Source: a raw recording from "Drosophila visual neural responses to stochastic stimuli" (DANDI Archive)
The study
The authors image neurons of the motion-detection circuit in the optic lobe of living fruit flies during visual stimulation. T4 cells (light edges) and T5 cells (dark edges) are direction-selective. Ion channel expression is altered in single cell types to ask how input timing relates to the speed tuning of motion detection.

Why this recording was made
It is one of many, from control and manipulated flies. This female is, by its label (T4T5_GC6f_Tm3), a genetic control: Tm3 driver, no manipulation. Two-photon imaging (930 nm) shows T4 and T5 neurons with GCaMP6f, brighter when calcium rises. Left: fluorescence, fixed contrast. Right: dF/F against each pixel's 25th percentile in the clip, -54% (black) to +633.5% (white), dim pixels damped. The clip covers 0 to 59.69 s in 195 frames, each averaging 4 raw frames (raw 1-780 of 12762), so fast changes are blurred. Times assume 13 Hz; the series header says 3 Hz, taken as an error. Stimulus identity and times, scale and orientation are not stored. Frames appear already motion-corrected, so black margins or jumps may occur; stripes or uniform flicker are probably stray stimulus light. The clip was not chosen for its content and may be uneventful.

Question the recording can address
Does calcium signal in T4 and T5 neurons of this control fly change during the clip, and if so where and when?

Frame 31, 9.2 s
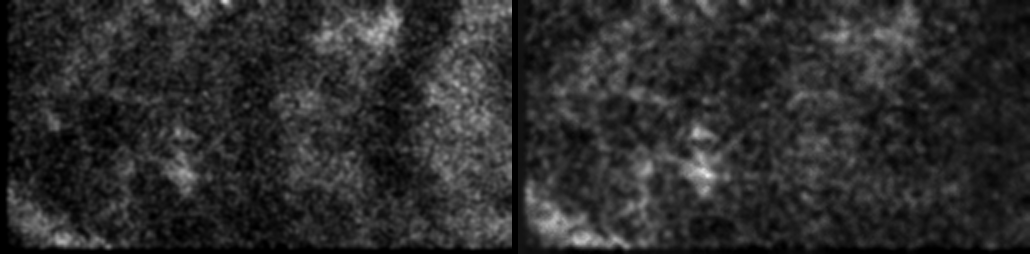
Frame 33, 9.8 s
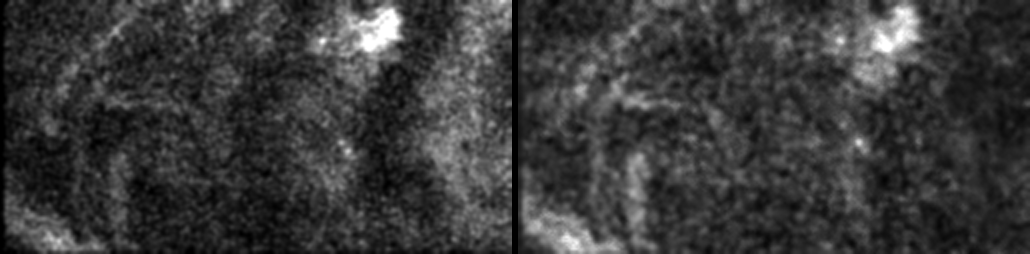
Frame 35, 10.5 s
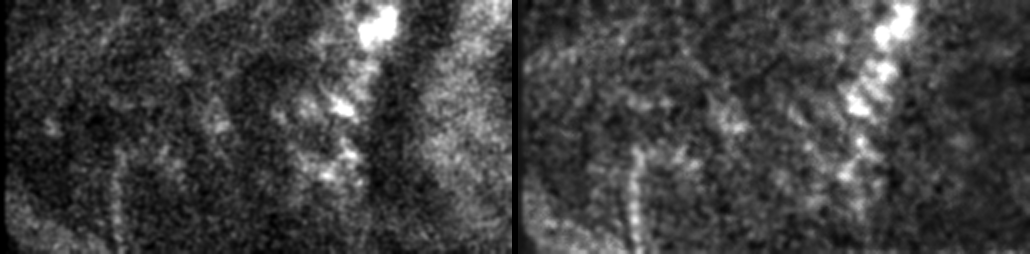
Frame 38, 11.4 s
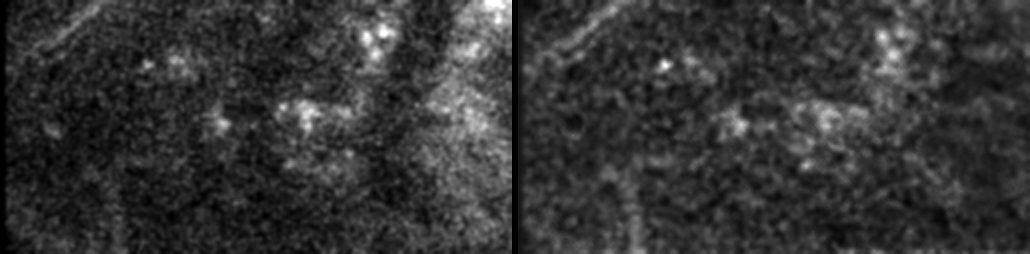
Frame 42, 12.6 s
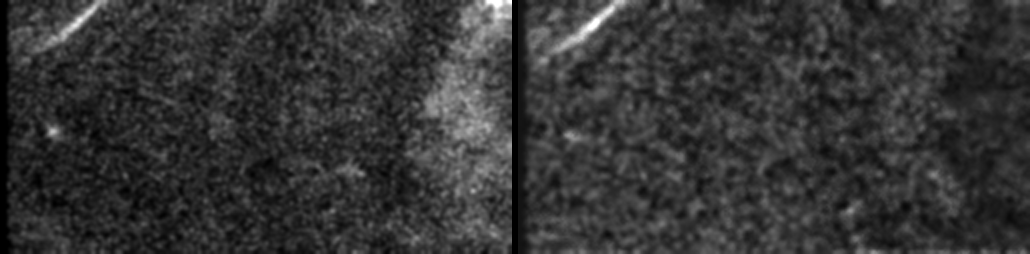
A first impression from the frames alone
Nested far-side processes light up in order, and the order appears reversed in the second brightening. Seen in frames: in the first brightening the far-corner tissue and outer arc are raised by 9.2-9.8 s (frames 31-33), a middle process joins, and only the inner hook is strong by 10.5 s (frame 35). The third brightening is similar: corner by 57.8 s (189), arc plus two hooks at 58.2 s (190), mostly the inner hook at 58.8 s (192). In the second, the inner hook is already clear at 34.5 s (113), while the outer arc and corner are stronger at 35.1 s (115) and the hook has gone. The notes report recurrence but not this change of order. Inference: parallel labelled axons with ordered receptive fields, crossed by stimuli moving in opposite directions, would do this. The main rival is a focal sweep through a curved structure, since nested arcs that shrink or grow are also what an axial movement would show. Only three events, a few frames each.

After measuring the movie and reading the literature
Fly motion-cell fibre and tissue reverse firing order
In one fly, a patch of tissue lights up before a thin hooked fibre in two bright episodes and after it in a third, most simply because something bright crossed the screen in a different direction, though the record of what was shown is missing.

T4 and T5 cells map visual space, so an edge crossing the screen should activate neighbours in sequence, and an edge returning should run the sequence backwards. The first reader saw such a reversal in bent processes at the far side of the image.

Two decisive tests cannot be run: there is no stimulus log and no calcium-insensitive marker. One test went against a simple account: across the whole main movie, latencies in events 1 and 2 are uncorrelated, not reversed (rho 0.15, interval spanning zero).

What is seen is narrower than first described. In 3 of 3 events of one fly, two structures keep a clear order: corner before hook (peaks 33, 35), hook before corner (113, 115), corner before hook (190, 192). Lags are +2.7, -2.5 and +1.5 frames with intervals excluding zero, and keep their sign with every background and mask width tried. The middle process is missing in event 2, and its outer arc is a different process, so a nested series is not shown.

The cause is inferred. Three of five other movies share the haze time course. One of them, rec_15982815, shows five ordered sweeps: bottom to top at the first rise and fall of haze, top to bottom at the second rise and fall, bottom to top at the third rise (rank correlations -0.97, about -0.9, +0.87, +0.94, -0.95). That is what bright then dark edges moving alternately in opposite directions would give. Two flies do not support it: rec_15982224 is ambiguous and rec_15982280 is positively correlated but noisy; two more are uninformative. In the main movie nearer layers do not reverse and one cluster is early in all events, so event 2 may be partly orthogonal.

Could processing have produced it? Averaging four raw frames blurs timing to 0.31 s; lags of about 2 frames exceed that, but finer order is lost, and event 3 is truncated by the excerpt. Fixed contrast cannot reorder peaks, and I used the fluorescence panel rather than dF/F, at 8-bit depth. A single plane can turn axial movement into apparent sequence: texture match holds in events 1 and 2 (0.78, 0.81 against 0.88) but falls to 0.61 in event 3, and rec_15982815 shifts by up to 5 px.

The nearest opened paper, PMC8769539, already shows T4/T5 retinotopy with moving edges; chiasm fibres are known to keep visual-field order. The source paper was not readable. What remains is an example in one fibre and one tissue patch of one fly: ordinary, low interest.

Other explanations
1. Event 2 is an orthogonal or oblique direction in this fly, ~20%. For: arc and middle process absent, nearer layers and whole field not reversed. Against: corner-hook lag nearly mirror-symmetric; clean reversal in rec_15982815 on the same schedule.
2. Focal or lateral movement, ~8%. For: nested arcs; no red marker; isolated 2.2 px vertical estimates at frames 30 and 186; the static spot fades from about 110 to 25 units; texture match falls to 0.61 in event 3. Against: match 0.78 and 0.81 in events 1 and 2 versus 0.88 in plateau; far-side signal absent at OFF transitions. In rec_15982815 registration error is up to 5.2 px and texture match 0.69-0.85 in events, so that movie is not motionless, but its sweep spans roughly 200 px.
3. Same pixels hold different cells with different intrinsic delays, no direction change, ~6%. Not excluded in the main movie; does not explain the five ordered sweeps of rec_15982815.
4. Noise, averaging or display processing, ~1%: see report.

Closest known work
NEAREST: PMC8769539 (opened at passages): two-photon GCaMP6f in T4/T5 terminals, ON and OFF edges in several directions, retinotopic organisation stated and receptive-field centres mapped. Same: cells, indicator, retinotopy, probable stimulus class. Differs: terminals, no event-by-event order in fibres in the passages read. Left as new: only an example of the order, and its reversal, in a far-side fibre and tissue patch of one fly.
PMC7069908 (opened at passages): T4 prefer ON edges, T5 OFF edges; four layers, four directions. No fibre order.
PMC5047565 (opened at passages): maps of T4/T5 terminals with gratings, which give no single sweep.
PMC6797552 (opened at passages): chiasm anatomy; fibres between medulla or lobula and lobula plate keep visual-field order, T4 cell-body fibres run in bundles. No activity.
PMC13211874 (opened at passages): ON/OFF edges, other cell types.
Not opened: PMC5582866, PMC12488493.

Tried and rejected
Haze shape in dark patches as a readout of direction: too noisy and mixed with calcium. Whole-field reversal in the main movie: not found with a measure that finds it strongly in rec_15982815 (-0.79, CI -0.89 to -0.54). Bright upper-left line after event 1 (frames 38-42, z up to 15): not in event 2, and event 3 ends too early. Hook top: z 3.4 at one OFF transition, so not clean enough to use. Bootstrap lines in a check did not print; redone in a check. Strong threshold at OFF1 in rec_15982815 weakens its sweep to -0.50 and -0.33 (n=33, 25).

